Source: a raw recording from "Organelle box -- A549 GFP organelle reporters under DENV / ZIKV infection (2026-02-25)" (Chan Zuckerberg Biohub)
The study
Live A549 human lung adenocarcinoma cells, each well carrying one GFP-tagged organelle marker, were imaged every 6 h on a spinning-disk confocal in two uninfected wells, a dengue-infected well and a Zika-infected well.

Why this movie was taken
It is one of 9 fields of the dengue well (C4) for the plasma-membrane marker, part of a collection made across markers and conditions; nobody chose it for what it shows. Left: GFP-tagged ATP1B3, the archive's maximum projection, which may not span the whole cell depth; gamma 0.7, fixed contrast, brightest parts can saturate. Right: label-free phase reconstructed from brightfield, one plane. Four frames, at 0, 6, 12 and 18 h after the first; filming began a few hours after virus was added, exact delay and dose not given. 0.352 µm per pixel. No channel reports which cells are infected. Cells can move, divide or detach unseen between frames. No correction for bleaching, drift or focus. Fields of one well may overlap and are not independent replicates; uninfected (A4, B4) and Zika (D4) fields are the comparison.

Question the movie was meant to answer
Do the distribution and brightness of ATP1B3, and the shape and number of the cells, change over 18 h in a dengue-infected well, and if so how?

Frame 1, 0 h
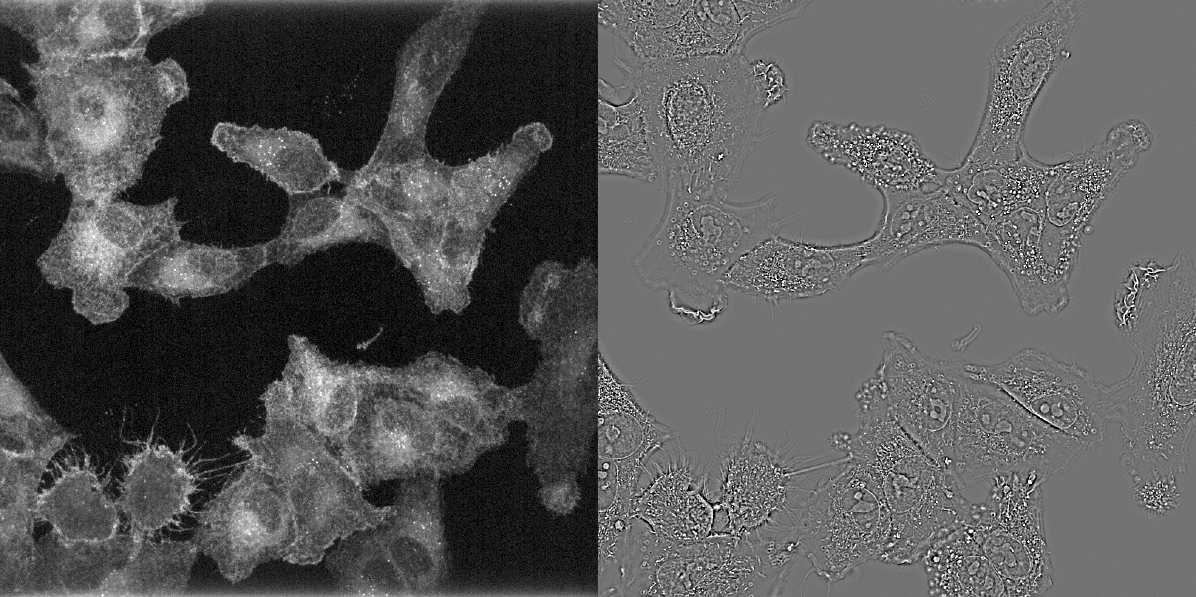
These A549 lung carcinoma cells carry GFP on ATP1B3, the β3 subunit of the Na⁺/K⁺-ATPase. From other work, β subunits pair with the catalytic α subunit in the ER, help it fold, and travel with it through the Golgi to the plasma membrane, where the pump maintains the sodium and potassium gradients; endocytosis returns some of it to internal compartments. The label here follows that route: it outlines cell edges, contacts and fine protrusions, but also fills a perinuclear haze, faint nuclear rims and bright puncta, probably ER, Golgi and endosomes or lysosomes. Part of the haze may be surface membrane projected over the thick cell centre.

Dengue replicates on remodelled ER membranes, so infection could disturb the pump's synthesis, delivery or turnover, or the cells' adhesion and survival.

The cells now form loose islands with open substrate between them. Most are spread, with intact nuclei and nucleoli in phase, and several push out folded, ruffling lobes. Two neighbouring compact cells bristle with ATP1B3-lined fibres, probably retraction fibres on daughters respreading after a division. A stray labelled strand on bare substrate is probably membrane left by a migrating cell. I see no widespread damage, but infection status is unknown.

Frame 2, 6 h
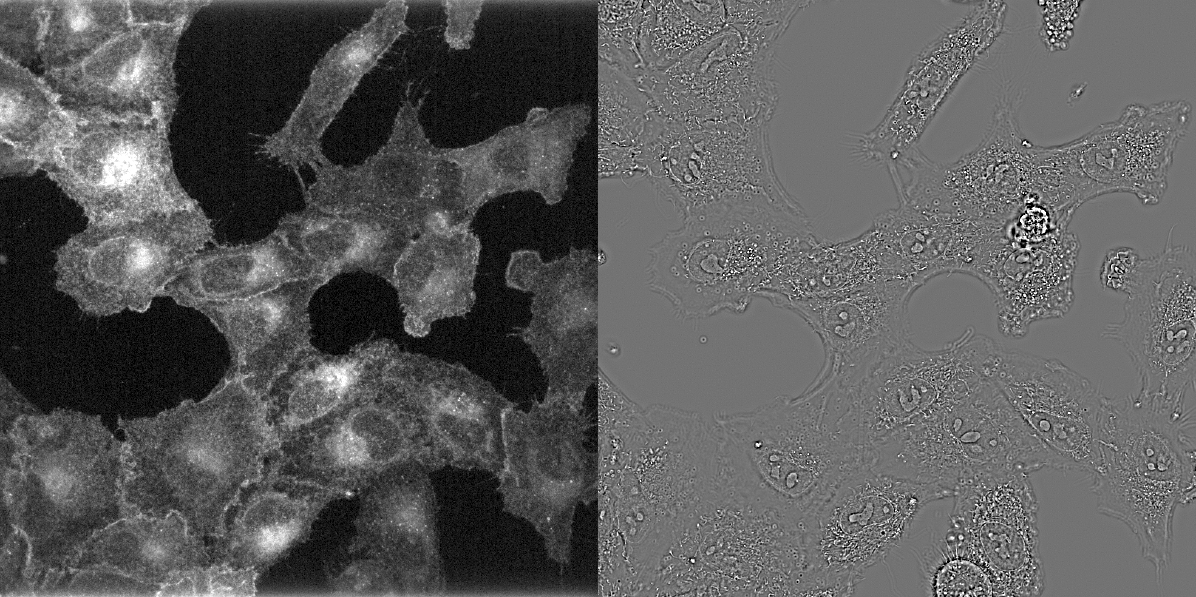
The A549 cells have spread and moved enough to join their islands: a cell now bridges the upper chain and the lower group across substrate that was bare, and ATP1B3 lines its new contacts. Cells now cover about 64% of the field, from 53%. An elongated cell above has largely pulled away, leaving fibres at its narrow end. The bristling pair is gone and flat cells lie there, which fits respreading after division, though a 6 h gap prevents tracing them. A smooth, round cell with short fibres at the lower edge is probably rounding for mitosis.

Inside many cells, ATP1B3 has gathered into a brighter patch on one side of the nucleus, while puncta are sparser. The patch position suggests the Golgi and recycling endosomes, so more pump subunit may be in synthesis or transit, or leaving more slowly. Three uninfected fields lose puncta over the same interval but their brightest cell centres do not brighten, so the puncta loss is not dengue-specific, while the patch could be. Repolarisation or thicker cell centres remain possible. Edges stay labelled, so there is no wholesale surface loss.

One refractile body on the island may be a dying cell or debris, but most nuclei and nucleoli look intact.

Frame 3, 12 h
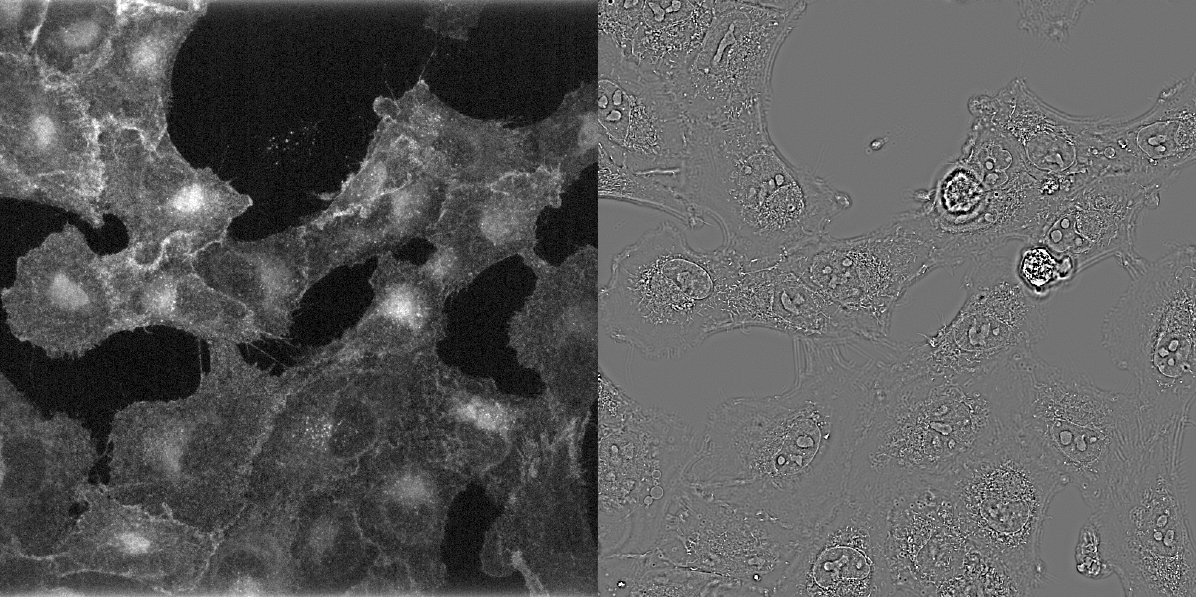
The A549 islands are being remodelled rather than simply filling in. The bridging cell has drawn back toward the upper chain, and thin ATP1B3-lined strands span the gaps that opened on either side; they are probably retraction fibres or tethers, drawn out where adhesions held. The islands have not separated: a broad process from the lower group still reaches the chain between those gaps, and a flat cell with a bright perinuclear patch makes a second link. Elsewhere the chain shows bright, folded contacts where membranes probably overlap. The elongated cell has left its earlier site, though I cannot tell whether it joined the chain or moved out of view. Labelled puncta remain where its narrow end had been, probably membrane shed during retraction.

The ATP1B3 patch beside the nucleus persists in many cells but has dimmed in some of the brightest, so pump subunit is not building up steadily there. Surface labelling persists but is also weaker, by roughly 15% along free edges, which is modest and could partly reflect thinner, more spread cells.

Two compact refractile bodies now sit on the chain. One lies in a round hollow against a neighbour's nucleus, possibly a dying cell being engulfed. Most cells stay flat with intact nucleoli, so I see no widespread cell death.

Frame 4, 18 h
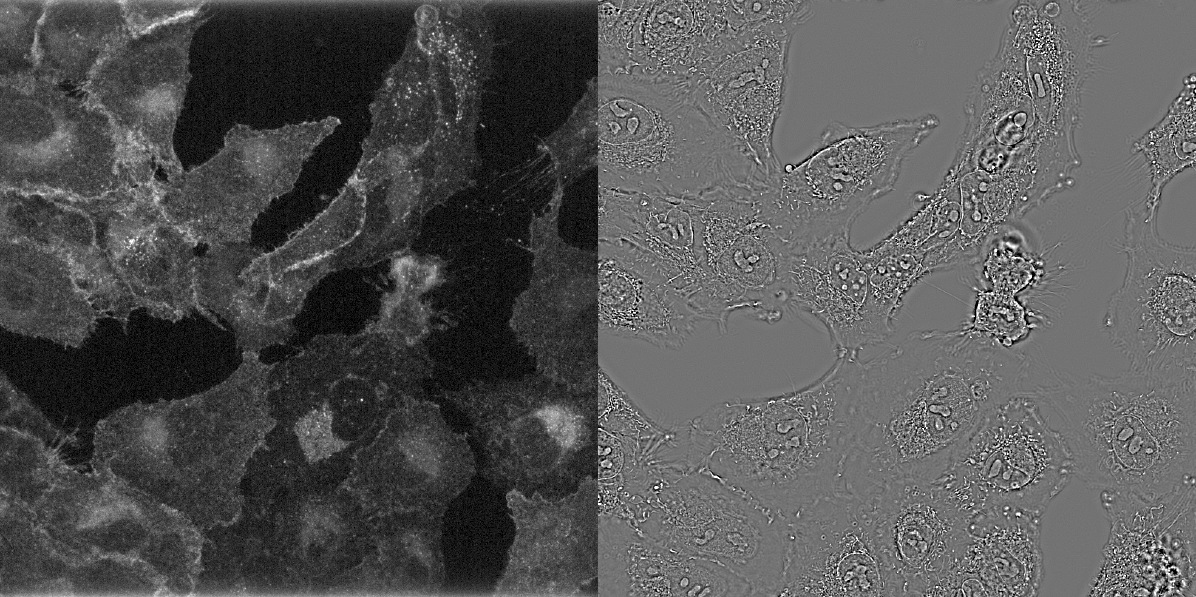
The A549 cells now carry clearly less ATP1B3. Interior signal is down about 40% and free-edge signal also about 40% since 0 h, and the field's total has dropped by about 30% in the last 6 h. Three uninfected fields on the same schedule kept their interior signal within about 20% and gained total signal, so bleaching is an unlikely main cause; phase detail is no softer, which argues against a large focus change. Less synthesis or faster turnover would fit: dengue represses host translation (PMC5225315), and ATP1B3 was halved in a fraction of dengue-2-infected A549 cells at 28 h (PMC3966871). Infection is not marked here, so this stays an inference.

The perinuclear patch has faded along with the surface in most cells, which suggests loss of pump rather than a general block upstream. One cell is an exception, with a sharp-edged patch beside its nucleus and very dim label elsewhere. Puncta crowd the far end of the upper chain.

That chain has lengthened and left its right-hand neighbour, leaving retraction fibres, while a narrow contact still reaches the lower group. Where the patch-bearing cell linked the groups, two compact, ruffled cells bristle with fibres, probably respreading daughters, though blebbing death is possible. Two refractile bodies lie inside the chain, possibly engulfed dead cells, and one cell at the lower edge looks vacuole-filled. Most nuclei look intact.

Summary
ATP1B3 is a β subunit of the Na⁺/K⁺-ATPase. It is known to assemble with α in the ER, pass through the Golgi and work at the plasma membrane, with some recycled through endosomes. At 0 h it outlines loose islands of A549 cells and also marks a perinuclear haze and puncta. By 6 h the cells have spread and joined, and many hold a bright ATP1B3 patch beside the nucleus, probably Golgi and recycling endosomes. At 12 h the bridge between islands has narrowed, leaving labelled strands beside it, and the label begins to dim. By 18 h the islands have rearranged again, and both the patches and the surface label have clearly faded. Compact, bristling pairs at 0 and 18 h are probably daughters respreading after division, and a round cell at 6 h was probably entering mitosis. A few refractile bodies (6, 12 and 18 h) and one vacuolated cell (18 h) suggest isolated stress or death. Most nuclei look intact.

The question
Yes for this field, though the cause is only inferred. Distribution: the perinuclear patch strengthens from 0 to 6 h, persists in many cells at 12 h and fades in most by 18 h. Brightness: edges and contacts stay labelled, but interior and free-edge signal each fall by about 40% over 18 h. Three uninfected fields lost only about 10–20% of interior signal and gained total ATP1B3 as cells multiplied, so bleaching is an unlikely main cause. A second dengue field fell by about 25% and a Zika field by about 40%. Shape: cells spread, retract and re-form contacts, but the covered area rises only from about 53% to 62–69%, against 40–46% to 72–91% in the uninfected fields. Number: roughly 25 nuclei become about 30, while one uninfected field went from about 20 to nearly 40; cells cross the field edge, so these are approximate. There is no mass loss. The pattern fits infection, in which host translation is repressed (PMC5225315) and ATP1B3 was halved in a fraction of dengue-2-infected A549 cells (PMC3966871). Infected cells are unmarked, fields of one well are not independent, and this field began denser, so dengue is not proved.

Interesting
1. ATP1B3 dims at the surface and beside the nucleus together, more than in uninfected fields. The cells may be making less pump or degrading it faster, rather than holding it upstream. Moderate confidence in the dimming, low in the mechanism. Test with viral antigen staining per cell, a pulse-chase of tagged ATP1B3 and lysosome or proteasome inhibitors.

2. One cell at 18 h has a sharp-edged, granular ATP1B3 patch beside its nucleus, about six times brighter than its surrounding cytoplasm. Granular cytoplasm fills the same area in phase. Compact patches in dim cells also appear in the Zika field, but I saw none so sharp in three uninfected fields at 18 h. It may be virus-remodelled ER or Golgi retaining pump; an overlapping lobe is less likely. Low to moderate confidence. Test with optical sections, ER and Golgi markers and NS3 or dsRNA staining.

3. Labelled fragments lie on bare substrate: a strand at 0 h, and puncta at 12 h where the elongated cell's narrow end had been. Migrating cells may shed pump-bearing membrane as retraction-fibre remnants or migrasomes. Moderate confidence in shedding, low in migrasomes. Test with minutes-scale imaging and tetraspanin-4.

